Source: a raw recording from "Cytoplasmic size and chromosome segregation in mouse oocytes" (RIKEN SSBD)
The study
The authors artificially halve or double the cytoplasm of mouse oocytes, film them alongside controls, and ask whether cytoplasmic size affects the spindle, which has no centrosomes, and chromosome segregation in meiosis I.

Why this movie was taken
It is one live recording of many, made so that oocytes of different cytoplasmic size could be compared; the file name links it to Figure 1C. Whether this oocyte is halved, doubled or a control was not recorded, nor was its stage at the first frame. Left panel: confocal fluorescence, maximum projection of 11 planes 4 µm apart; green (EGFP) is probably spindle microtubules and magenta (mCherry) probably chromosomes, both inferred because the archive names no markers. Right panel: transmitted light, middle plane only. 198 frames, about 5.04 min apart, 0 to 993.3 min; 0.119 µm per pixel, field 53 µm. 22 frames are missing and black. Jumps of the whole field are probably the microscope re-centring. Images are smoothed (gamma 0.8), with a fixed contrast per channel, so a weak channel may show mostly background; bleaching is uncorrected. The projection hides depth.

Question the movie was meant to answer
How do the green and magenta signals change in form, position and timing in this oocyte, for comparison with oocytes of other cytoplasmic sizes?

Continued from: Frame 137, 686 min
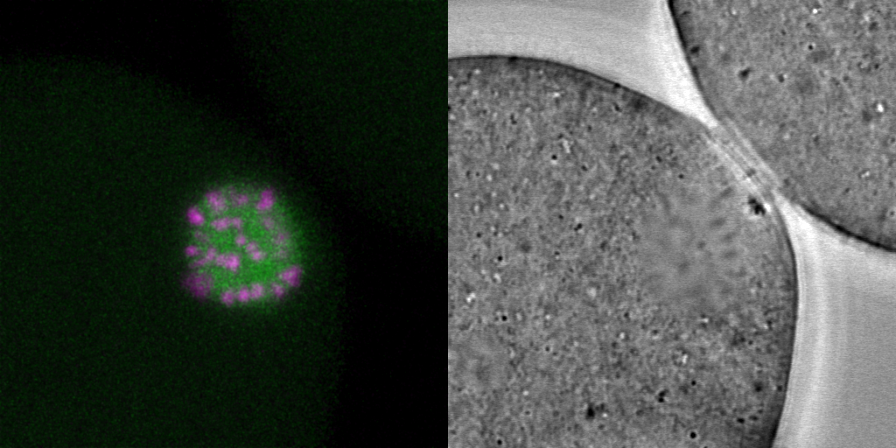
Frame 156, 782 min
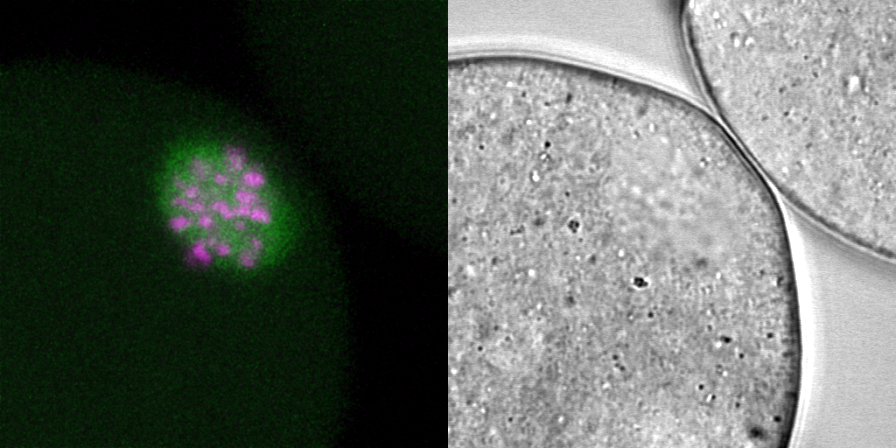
The oocyte is keeping its retained chromosomes in what is probably a metaphase II plate, with no visible sister separation about 140 min after the microtubule bridge disappeared. The compact bodies, presumably dyads, stay spread across a disc about 12-14 µm wide through 751 min. One bright rim body remains at the same corner while others shift only locally, as expected if opposing pulls hold them.

By 766 to 782 min, microtubules extend past the chromosomes on two opposite sides and the plate narrows along that direction. In transmitted light at 782 min, some bodies look bright and others dark, suggesting different depths. This repeats the signs of plate tilt seen before anaphase I and supports my 686 min disc reading over a prometaphase belt. The emerging spindle axis runs roughly along the nearby cortex, and the spindle keeps a similar distance from it, so no further migration is evident.

In other work, Emi2 restrains APC/C to hold unfertilized mouse eggs here; this interval is too short to establish arrest.

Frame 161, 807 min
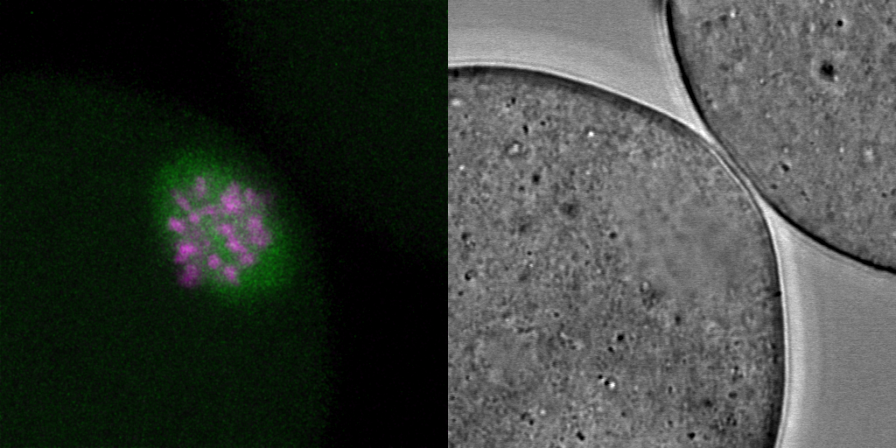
The oocyte is still holding its retained chromosomes in a probable metaphase II plate, about 165 min after the microtubule bridge disappeared, and its sisters have not visibly separated. Roughly 20 compact bodies remain, with some overlap, as expected for 20 intact dyads. The bright body at the rim keeps its corner, while others shift or change overlap locally from frame to frame. Balanced, opposing kinetochore pulls would allow such small movements without loss of the plate, though attachments are not reported.

Microtubules still extend past the dyads on two opposite sides, slightly farther by 807 min, but the plate stays about 12-13 µm across. The spindle is therefore probably only partly tilted and has turned little further. From 787 to 802 min, dyads across the disc look similarly dark in transmitted light, so the depth difference I inferred at 782 min is less secure; their fading at 807 min probably reflects focus.

The spindle keeps its place beneath the cortex facing the neighbouring oocyte, without bulging or migration. This fits metaphase II arrest, but does not yet prove it.

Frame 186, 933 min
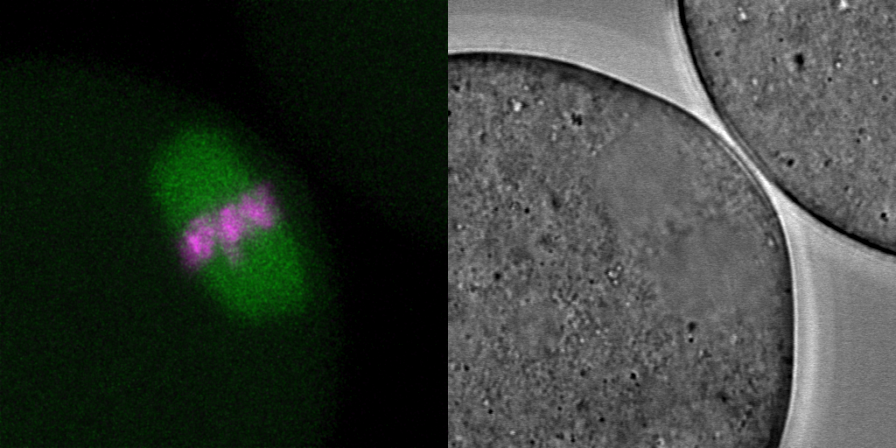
The oocyte is holding its dyads on a bipolar metaphase II spindle, now seen almost side-on. By 933 min they form a narrow band, about 12 µm long and 4 µm thick, across the middle of a spindle about 25 µm long. This strongly supports the plate reading over a prometaphase belt. The poles stay broad, as expected without centrosomes.

Most of the turn comes early. Between 807 and 847 min the projected spindle lengthens from about 20 to 24 µm while the plate narrows, as a tilted spindle would when swinging side-on. Length then changes by only about 1 µm; the plate is slightly broader again from 852 to 892 min, then tightens by 933 min. Rocking of the spindle or oocyte probably explains much of this; improved alignment could contribute to the late tightening. One body still projects slightly toward the lower pole.

The spindle lies roughly parallel to the cortex, with a thin granular layer between them and no protrusion. Sisters remain unseparated about 295 min after the microtubule bridge disappeared, making metaphase II arrest more likely. Balanced kinetochore pulls and Emi2-restrained APC/C would fit, but neither is reported here.

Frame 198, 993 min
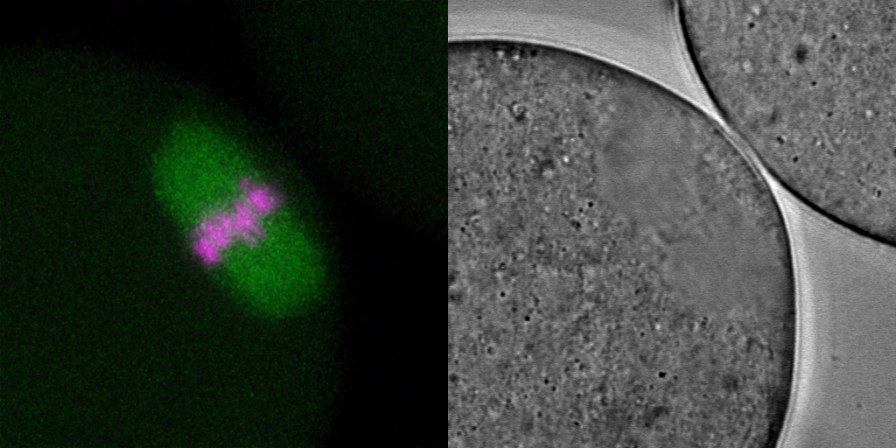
The oocyte is holding its dyads on the metaphase II spindle to the end of the recording, about 355 min after the microtubule bridge disappeared. They stay in one band across the spindle's middle, with broad microtubule-filled halves on either side and no sister separation. The band's outline keeps changing: dyads flare at its inner end by 963 min, and one or two project toward each pole at 993 min. Small oscillations under balanced kinetochore pulls could do this, as could slight rocking.

The spindle axis is steady to within a few degrees until 988 min and swings about 5-7° in projection only in the last frame, with less than about 1 µm of approach to the cortex. One frame cannot separate a lasting turn from rocking. Its slightly greater length, roughly 25 to 26 µm, may reflect reduced tilt. The cortex does not bulge, so this is not anaphase.

Such stability makes metaphase II arrest the best reading, although activation was never tested. For comparison across cell sizes, homologs separated about 515-525 min after envelope breakdown, without an obvious laggard; cytoplasmic size remains unrecorded here.

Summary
This oocyte completed meiosis I and was still at metaphase II when the recording ended. It began in prophase arrest, with a large nucleus and chromatin ringing the nucleolus. The envelope broke down between 20 and 25 min, and microtubules, probably nucleated around chromatin and by unresolved organizing centres, surrounded the chromosomes by 50 min. The mass elongated from about 24 to 33 µm into a broad-ended spindle. Most bivalents gathered at its equator by 232-252 min, and a plate, often seen tilted or end-on, persisted until 539 min.

Homologs had separated by 544 min, presumably through APC/C and separase. Spindle elongation and midzone bundling followed, and two cortical bulges appeared between 544 and 550 min. A furrow, presumably driven by actomyosin, squeezed the midzone from about 590 min, and the microtubule bridge was gone by 640 min. One set entered a polar body. The retained set was already spread over a new microtubule mass by 640 min, with no visible intervening nucleus. Its dyads formed a probable plate by 686 min, seen nearly side-on by 933 min and unseparated at 993 min.

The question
The movie answers the question partly. Timing and form are clear for this cell: breakdown at 20-25 min, most bivalents aligned by 232-252 min, and homolog separation at 539-544 min, about 515-525 min after breakdown, without an obvious laggard (544-560 min). Near side-on, the metaphase I spindle was about 30 µm long at 252 min and 28 µm at 504-514 min; its length was hidden during the end-on views between. The metaphase II spindle was about 25-26 µm long, with its plate best shown at 933-993 min. In projection, the spindle centre drifted slowly from about 16 µm from the nearest visible cell edge at 106 min to 11 µm by 504-539 min, although the cell margin also flattened; motion in depth is not shown. Precise alignment cannot be scored and marker identities are inferred. The oocyte's size class is not recorded and its whole outline is not shown. A circle through its round edge at 35-66 min gives roughly 70 µm, larger than about 55-58 µm in two other oocytes of the set, but this is only an estimate. One cell cannot show an effect of cytoplasmic size.

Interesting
1. The cortex raised two bulges, one beside each homolog set, while the spindle lay parallel to it (550-570 min), and the spindle axis then swung by about 40° (570-580 min). In mouse anaphase II, two protrusions, spindle rotation and collapse of one protrusion are known, with Ran-GTP patterning the cortex (PMC8448345). Something similar may happen here in meiosis I. I am confident of the bulges, but not of the cause, nor whether the spindle rotated or the oocyte rolled. Imaging F-actin and myosin in 3D, with Ran perturbed, would test this.

2. Chromosomes in the polar body stayed condensed and split into two clusters flanking microtubules (661 min). Cdk1 activity may persist or return there as in the oocyte. I am fairly sure of the arrangement, but not that it is a working spindle. Cdk1 and kinetochore reporters would help.

3. The metaphase II spindle changed its apparent tilt (766-933 min) while its centre stayed about 10 µm from the cortex. It may be loosely tethered and rocking, or the whole oocyte may roll; my confidence is low. Tracking cortical landmarks in 3D, with and without actin inhibitors, would separate these.

